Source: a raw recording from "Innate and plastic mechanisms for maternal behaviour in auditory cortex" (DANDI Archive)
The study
Mouse pups away from the nest emit ultrasonic distress calls, and virgin females can learn to retrieve them while co-housed with a mother and litter. The authors imaged calcium in excitatory or inhibitory auditory cortex neurons of female mice during pure tones, recorded pup calls and calls made faster or slower.

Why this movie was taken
It is one of many recordings made to compare neural responses across calls, cell types and pup experience; it was not chosen for what it shows. Mouse EV31 (C57BL/6) is a pup-experienced, co-housed virgin female. Two-photon imaging in vivo of left auditory cortex, inhibitory neurons; a cell brightens as calcium rises with firing. The indicator is not named. Pup calls with altered inter-syllable intervals were played, but sound times are not stored, so no change can be tied to a particular call. One grey panel: raw frames 919-1152 of 1220, about 3.9 per second, shown as 0 to 58.62 s (230 frames). A 5-frame (1.3 s) running mean and slight smoothing blur fast events; fine flickering grain is photon noise. Contrast is fixed. Motion and bleaching are uncorrected, scale is not recorded, and the picture may be rotated or mirrored.

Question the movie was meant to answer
Do inhibitory neurons in an experienced female change their calcium signal while tempo-morphed pup calls are played, and which cells do so?

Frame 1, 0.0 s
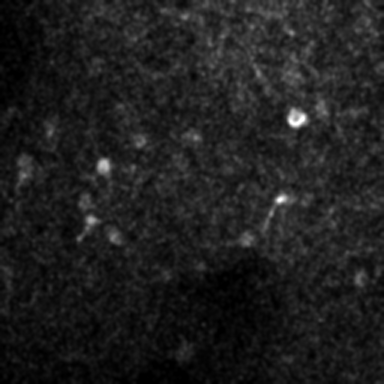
Inhibitory interneurons of the auditory cortex, roughly a tenth to a fifth of cortical neurons in other work, are the cells carrying the calcium indicator here, which fits the dozen or so labelled somata scattered among unlabelled, unseen excitatory cells. When an interneuron spikes, calcium enters through voltage-gated channels and the indicator brightens within a fraction of a second, then fades over a second or more as pumps and buffers clear the calcium. These cells release GABA, and different classes target excitatory cell bodies, dendrites or other interneurons, so they shape how the cortex follows the rhythm of syllables. The recording asks which of them respond when pup calls are played at altered tempo to a female with pup experience.

At this moment one neuron is brightest, as a ring of cytoplasm around a dim nucleus, the usual sign of an indicator kept out of the nucleus. Two others show a soma with a process, probably a dendrite, and several more are faint. Fine neurites give the surrounding neuropil a weak glow, while the large dark area is probably shadowed by a blood vessel. One frame cannot separate firing from high resting calcium, strong expression or better focus, so this is only the starting level.

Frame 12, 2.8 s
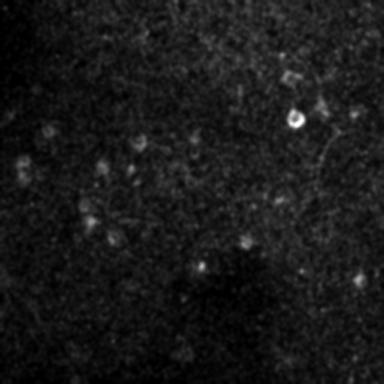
The cortex is probably shifting in depth relative to the focal plane, so the thin optical section is cutting each interneuron at a new level, and most of this brightening and fading need not be firing. The cell beside the brightest one shows this best: its soma and nearby process sharpen by about 1 s, then fade while a thinner stretch farther along appears as a curved neurite by 2.3 to 2.8 s. A calcium signal spreading along a dendrite would normally take milliseconds, and would not expose one segment after another over two seconds. Meanwhile the brightest cell opens into a cleaner ring around its nucleus, the lower neuron loses its dendrite, and other somata come into view, including one beside the dark area.

One neuron in the opposite cluster brightens around 1 to 1.8 s and then dims, but its process also drops out of view, so calcium and focus cannot be separated. Its compact neighbour, the second brightest soma at the start, loses nearly half its signal by 2.8 s, which could be calcium clearing after earlier firing or a soma leaving the section. No cell can yet be called responsive. Whether brain movement or refocusing caused the shift is unknown.

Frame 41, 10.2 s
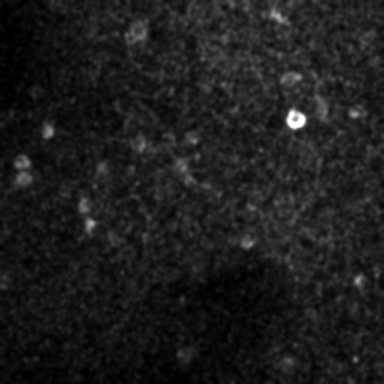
The cortex probably moves back and forth through the focal plane, rather than drifting one way. A neuron far from the brightest cell appears as a ring with a curved process by 4.1 s, loses its soma at 6.7 s while the process remains, and shows its soma again by 10.2 s. The curved neurite near the brightest cell does roughly the opposite, returning at 6.7 to 7.7 s. Synchronous firing would not make whole cell shapes alternate like this, and somata barely move sideways.

The brightest interneuron behaves differently: its cytoplasmic ring brightens and thickens through both swings, making it the best candidate so far for a real calcium rise from sustained firing. Its shrinking nuclear gap could also mean a cut off the nuclear centre, or display saturation. In the opposite cluster, a touching pair and two nearby cells brighten together by 9 to 10.2 s, from shared input or from local tilt. The neuron at the edge of the dark area peaks near 6.7 s and then fades, while its neighbour disappears; focus could explain both.

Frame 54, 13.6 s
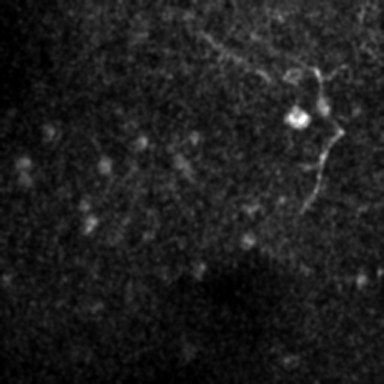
The cortex probably passes through one level near 12 s and then moves to another, so two different sets of interneurons come up in turn. Between 11 and 12.5 s several cells brighten together and fade again by 13.6 s: the central neuron, the small profile by the dark area, a soma across that area, and the neuron at its edge, which more than doubles. Firing from shared input could do this. But the distant ring-shaped soma falls to about a third over the same period, and a short neurite appears and vanishes with the group, so a new level explains it at least as well.

By 13.1 to 13.6 s the interneuron beside the brightest cell lies along the plane with much of its arbor. Its curved neurite, a thin trace at 11.3 to 11.8 s, has become a long process with a side branch, while the soma sharpens and a second, branching process leaves its other end. Thin, slightly beaded dendrites are common in cortical interneurons. A calcium rise may add to this brightness, but would not explain why a separate oblique neurite appears too.

The brightest interneuron stays intense until about 12.5 s, then dims, broadens and loses its nuclear gap. That fits a cut nearing the edge of its soma, so the dimming cannot be read as calcium clearing.

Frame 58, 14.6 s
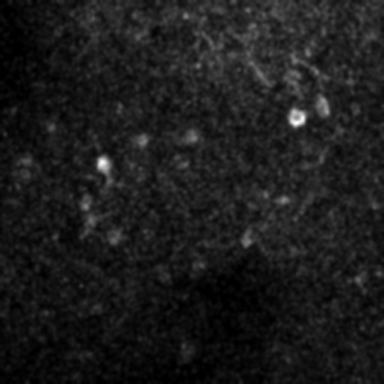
The cortex probably shifts in depth again, carrying the long dendrite beside the brightest interneuron out of the imaged section. This dendrite thins by 14.1 s and is reduced to faint stretches near its side branch by 14.6 s, while its parent soma dims and then returns larger, with a crisp oval rim. Calcium clearance would dim the cell without redrawing it like this. The running mean may also stretch an abrupt movement into this gradual fade.

The brightest interneuron regains a compact ring around its nucleus, confirming that its earlier dimming was not simply calcium clearing. Its broad outline at 13.6 s better fits a level where dendrites leave the soma, or averaging across movement, than the edge cut I suggested.

In the opposite cluster, one neuron brightens strongly through 14.6 s as the touching pair fades, making it a new candidate for firing. But its process appears too, and a neighbour below it emerges, so refocusing remains possible.

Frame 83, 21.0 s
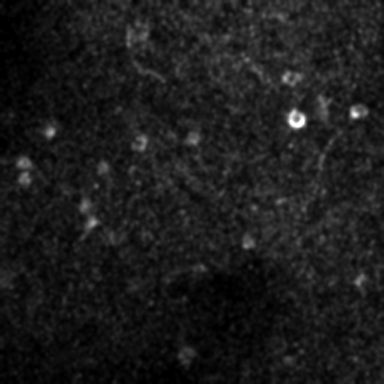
One interneuron now gives better evidence of a calcium rise, although the cortex still probably moves through the focal plane. The candidate in the opposite cluster stays intense to 16.6 s after losing its process. By then the long dendrite, lost at 15.6 s, has returned with its side branch in much the same view as at 13.6 s, yet the candidate is about five times brighter than it was then. It falls to less than a third by 18.4 s, which would fit firing followed by calcium clearance.

Depth still competes with that reading, because the two sections are not identical and this cell was also bright at the opening. A small neuron near the far end of the dendrite peaks at 15.6 to 16.6 s with the same process it showed then, so a return towards the opening level explains its peak well. The dendrite's parent soma and a soma beyond the dark area each about double by 17.2 s and then fade, from either cause. From 17.9 s two ring-shaped somata emerge around the brightest cell, and by 21.0 s the distant ring and its curved process are back, as is the touching pair.

The brightest interneuron remains a strong ring throughout, which weakens my earlier choice of it as the best candidate; high resting calcium or strong expression would also explain it.

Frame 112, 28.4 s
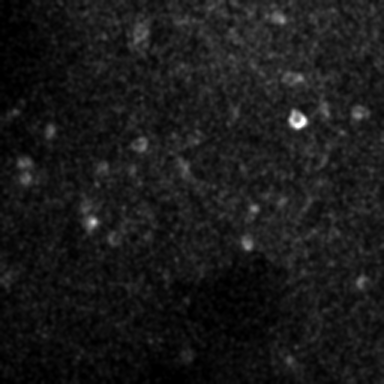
The interneuron at the edge of the dark area now gives the clearest sign yet of a brief calcium rise in that cell, probably from a short bout of firing. Its compact soma is moderate at 25.9 s, more than doubles by 27.1 s and is back near its earlier level at 28.4 s, without moving sideways. The small labelled profile beside it barely changes between 25.9 and 27.1 s and the soma across the dark area stays flat, so a depth shift across the whole field is an unlikely explanation. The touching pair and a neighbour in the opposite cluster do brighten in the same second, by a quarter to nearly half, from shared input or a local tilt. Without sound times the rise cannot be called a response to a pup call.

Depth still varies elsewhere: the long dendrite and the distant curved process are lost by 23.6 s, a central neurite appears around 25.9 to 27.1 s, and the distant soma returns at 28.4 s without its process. One cell of the touching pair and the ring next to the brightest cell rise together to a peak at 22.3 s, again with either cause possible. The brightest interneuron stays a ring but is not steady: it gains about a fifth by 23.6 s and loses about a quarter between 27.1 and 28.4 s.

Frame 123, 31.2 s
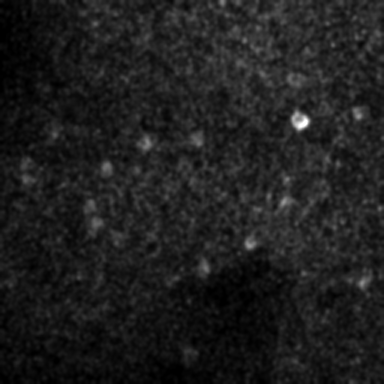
The cortex probably slides slightly sideways as well as in depth, so this interval mostly shows new levels of the interneuron network rather than a shared change in firing. Somata across the field, including the brightest cell and the touching pair, shift together by a fraction of a cell diameter, which calcium cannot cause. The distant ring-shaped soma and the central neurite are nearly gone by 29.4 s, while a central soma and another at the margin of the dark area emerge gradually through 31.2 s.

In the opposite cluster, the neuron that brightened around 1 to 1.8 s is bright again at 28.4 s and fades over about 2 s until it is little brighter than its neighbour. That pace fits calcium clearance after firing, but its outline also broadens, so focus remains possible. The candidate that was intense near 16 s is a different cell there, and it brightens slightly. A small neuron near the long dendrite's former course brightens by 31.2 s with short processes, equally ambiguous.

The interneuron at the edge of the dark area changes from a compact soma to a cup shape, so its earlier apparent calcium rise is less secure than I suggested.

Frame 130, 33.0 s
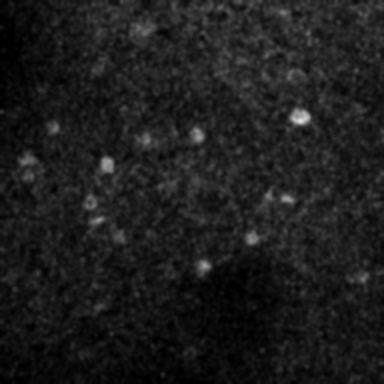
The cortex probably moves to another depth again between about 31.7 and 32.5 s, with a small sideways slide, so different slices of the same interneurons replace one another. In the opposite cluster, one of two adjacent neurons becomes a clean ring around its nucleus while the other narrows to a short streak, probably a proximal dendrite or a cut near the soma's edge. The small neuron near the long dendrite's former course likewise becomes a short bar beside a newly exposed hooked neurite, and the neuron beyond the brightest cell disappears. Firing cannot redraw cells this way.

The compact neuron in the same cluster that was intense near 16 s brightens again, to nearly twice its 31.2 s level by 32.5 s, and stays bright. A calcium rise could explain this, but its outline sharpens as its neighbours change shape, and a central soma and one on the dark margin gain about half over the same period. The brightest interneuron widens into an oval and dims slightly, so that is not clear calcium decay. The cup-shaped cell by the dark area becomes compact again, supporting my doubt about its earlier rise.

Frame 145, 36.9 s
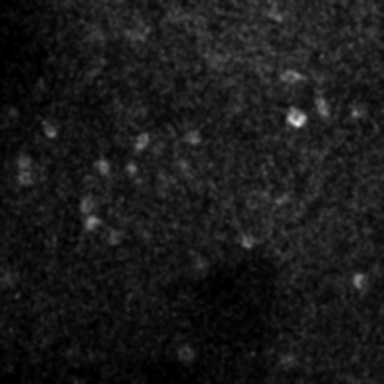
The cortex probably drifts gradually through the focal plane over these 4 s, so one set of interneurons again replaces another. The distant soma, in view faintly until about 34.5 s, fades, while a soma next to the brightest cell becomes a ring by 34.3 s and then shows a short process. The elongated parent soma of the long dendrite is lost at 34.8 s and emerges on the brightest cell's other side at 36.3 s, with a faint oblique trace that is probably part of that dendrite. Somata that return along with their own neurites favour anatomy over new shared firing.

The compact neuron in the opposite cluster loses half its signal by 33.8 s, soon after its rise at 32.3 s. A brief calcium rise would fit, but the clean ring near it blurs at the same time, so focus is not excluded. The cell at the edge of the dark area changes little until about 36 s and then dims slightly. The second soma on that margin fades steadily to less than a third over the interval, more slowly than calcium usually clears and while its neighbours change level, so loss of focus is the better explanation. The brightest interneuron regains its nuclear gap although it reaches its dimmest level so far near 34.8 s.

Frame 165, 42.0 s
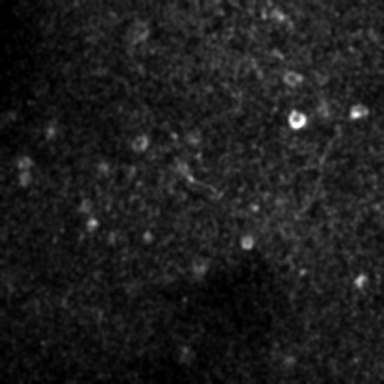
The cortex probably steps to another depth between 37.6 and 38.7 s, then stays fairly close to that level. The elongated parent soma of the long dendrite fades with its short process, just as the soma beyond the brightest interneuron brightens and a thin neurite comes into view near the field's centre. Because one neighbour is replaced by another, anatomy explains that brightening at least as well as calcium. The long dendrite becomes traceable from 40.2 s, when its own soma is already dim, which fits a new cut rather than a signal spreading from the soma. The brightest neuron shows a crisper ring around a darker nucleus, and one neuron in the opposite cluster also opens into a ring, as expected of cuts nearer mid-soma.

The soma beyond the brightest neuron keeps climbing, to about three times its 36.9 s level by 41.2 s, and then begins to dim. Sustained firing or a slow drift of the tissue could produce this. The brightest neuron shows no distinct transient. From about 41 s the cell at the edge of the dark area and the soma across that area begin to brighten together, but the edge cell rounds up too, leaving focus possible.

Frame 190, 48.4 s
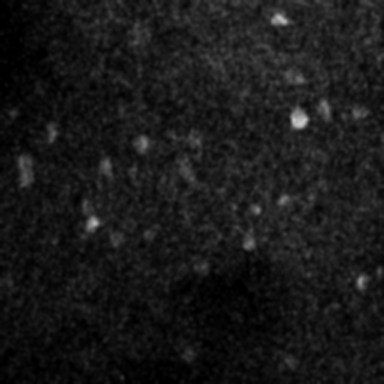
The interneuron at the edge of the dark area and the soma across that area probably both fire for a few seconds, now the strongest case for real calcium rises. The edge soma brightens sharply between 42.0 and 43.0 s, is most intense at 44.5 to 45.1 s and drops back by 46.3 s, a pace that fits sustained spiking followed by clearance. The soma across the dark area rises by a similar proportion, peaks at the same time and fades more slowly, perhaps from shared input.

A change of level contributes early on. The soma beyond the brightest cell loses about half its signal by 43.0 s, and the short neurite seen near 12 s, when both cells also brightened, returns at 42.5 to 43.5 s. By 45.1 s that neurite has gone and the distant ring-shaped soma is back, yet both cells are at or near their peaks, so calcium explains this later part better than focus does. The small profile beside the edge cell changes little, and part of the long dendrite remains visible. This partly restores the reading of the edge cell's rise near 27 s.

A soma at the field's margin more than doubles by 47.4 s and fades, equally ambiguous. By 48.4 s the cortex is probably sliding sideways: the touching pair merges into a column and several somata stretch along the same axis. The brightest neuron loses its nuclear gap and dims then, so that is not clear calcium clearance.

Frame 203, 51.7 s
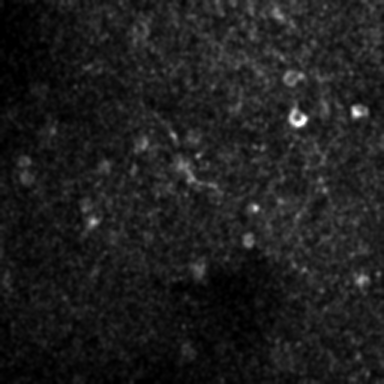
The cortex probably settles at a different depth after its sideways slide, bringing the arbor of a central interneuron into the imaged section. That neuron's process is faint at 50.2 to 50.7 s, then becomes a kinked dendrite by 51.7 s, while a separate oblique neurite appears on its other side. A spreading calcium signal would not take this long, and the touching pair separates again into two somata by 50.7 s, so steadier tissue and refocusing explain more than firing does.

The brightest interneuron supports this: its nuclear gap returns by 48.9 s, blurs at 50.2 s, then becomes a crisp ring with a short process, so its earlier dimming was not lost calcium.

Two somata are possible firing candidates. The one beyond the brightest cell, away from the field's centre, doubles steadily from 50.2 to 51.7 s. Sustained spiking could do this, but its outline sharpens too and no decay is visible yet. The soma across the dark area nearly triples to a peak at 50.9 s, but it had faded during the slide, so refocusing may explain its return. Two small profiles near the dark area exchange brightness, the first fading by 50.2 s before the second rises at 51.2 s, again probably a change of level.

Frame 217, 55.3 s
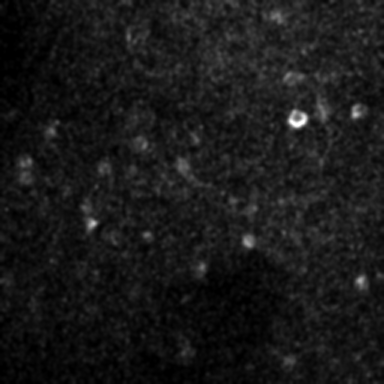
The interneuron at the edge of the dark area brightens about three and a half times between 51.7 and 53.2 s, probably in another brief bout of firing, although a change of level contributes. It stays intense at 53.5 s, then fades over about 2 s to somewhat above its starting level. It remains compact and in place throughout. A fast rise and slower fall fit calcium entry during spiking followed by clearance, though the running mean blurs both.

The rise is not private to this cell. The small profile near it, another small soma towards the opposite cluster and the soma across the dark area peak between 52.5 and 53.2 s, while the soma beyond the brightest neuron loses about half its signal by 53.5 s. The short neurite seen with the rises near 12 and 43 s is back as well, so the tissue has returned close to that level. This could brighten the group without any firing; shared input could do so too. Two things still favour calcium in the edge cell: it is more than half again as bright as at the same level near 12.3 s, and it peaks about 0.7 s after the small profile and the central neuron and outlasts them. The rise cannot be tied to a call.

The central neuron's kinked dendrite fades by 54.0 s, and the brightest neuron stays strong while its nuclear gap shifts and widens.

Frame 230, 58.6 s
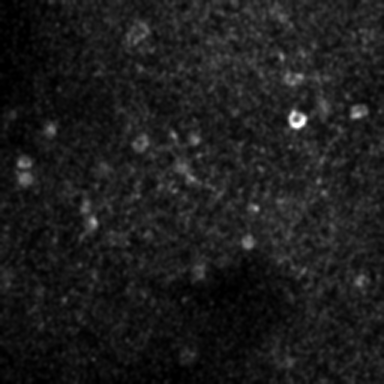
The cortex probably makes a brief excursion through the focal plane near 56.8 s and returns close to its earlier level. The central neuron loses its kinked dendrite by 56.3 s, is nearly gone at 56.8 s, and shows the dendrite again by 58.1 s. The small profile near the active cell disappears and returns with it. The long dendrite's parent soma brightens at 55.8 to 56.3 s and then dims, so focus explains that rise at least as well as firing. By 58.6 s the distant ring is back and the touching pair is crisper.

The interneuron at the edge of the dark area offers a useful check. Its soma narrows and loses over a third of its signal between 55.3 and 56.3 s, then regains much of that by 58.6 s along with the small profile. Part of the fall may be the end of calcium clearance, but the recovery suggests that focus alone can change this cell's brightness noticeably. That is still far less than its rise at 53 s, and by 58.6 s the section resembles the one at 53 s while the cell is only about a third as bright. Focus alone therefore explains the larger rise poorly, and no new bout follows. This remains the best candidate for firing, but its relation to pup calls is unresolved. The brightest neuron ends as it began, a strong ring without a clear transient.

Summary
Auditory cortex interneurons release GABA and shape how excitatory cells follow sound. When one spikes, calcium entry brightens its indicator; pumps and buffers then clear the calcium over about a second or more. About a dozen labelled interneurons are visible at once here, most as somata, some with dendrites.

The cortex probably moved repeatedly through the focal plane, which explains most of the apparent activity. The long dendrite was lost by 14.6 s, returned at 16.6 s and was lost again. The touching pair merged at 48.4 s and separated by 50.7 s, and the central neuron's dendrite vanished at 56.8 s and returned by 58.1 s. Near 12, 43 and 53 s the tissue came back to much the same level.

Against this, the interneuron at the edge of the dark area rose two- to threefold or more at 12.3, 27.1, 43 to 45.1 and 53.2 s. Three of these rises fall at that recurring level, and several neighbours brightened with them, so focus or shared input contributes. But in similar sections its brightness differed up to threefold, and near 45 s it and the soma across the dark area stayed bright after the level had changed. The brightest interneuron stayed a strong ring without a transient that could be separated from its cut level. Shared firing is possible but not established.

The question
The movie answers this partly. At least one inhibitory neuron in this experienced female, the cell at the edge of the dark area, probably changed its calcium signal. The best evidence is its late brightness at 44.5 to 45.6 s, its rise at 25.9 to 28.4 s, which few nearby cells shared, and the large rise at 51.7 to 55.3 s, where a change of level also contributes. The soma across the dark area is a second candidate near 45 s. A neuron in the opposite cluster is a third at 14.6 to 18.4 s, when it was far brighter than in a similar section about 3 s earlier. In another recording of the same field, with steadier tissue, the edge cell and the soma across from it each changed several-fold at partly different times, which supports firing.

Other changes cannot be separated from focus, so neurons that seem silent are not proven unresponsive. Without sound times, no rise can be called a response to a pup call or to its tempo, and one female cannot show an effect of experience.

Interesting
1. The edge interneuron showed repeated, seconds-long rises, often together with the same few neighbours. These cells might share input, or simply lie in focus at the same depth. I am fairly confident that the edge cell's calcium changed, but not how much of each rise is calcium or what caused it. Motion-corrected volumetric imaging with logged calls, silent trials and later identification of its class would test this.

2. The brightest interneuron stayed bright, varying about twofold without a clear transient. Steady firing, high resting calcium or strong expression could each explain it, and indicator saturation could hide spikes. I am confident of the brightness but not the reason. Targeted recording, or a second calcium-independent label, would separate these.

3. The cortex shifted repeatedly, which may mark the mouse moving or becoming aroused. In other work, arousal and running raise or lower the activity of individual auditory cortex neurons, including somatostatin interneurons [PMC10216262], and correcting depth motion substantially changed the apparent link between running and synaptic calcium signals of visual cortex interneurons [PMC7318612]. The same events could therefore alter both focus and activity. I am confident of the shifts, but this link is a guess. Video of the face, pupil and running, with a structural label to track depth, would test it.

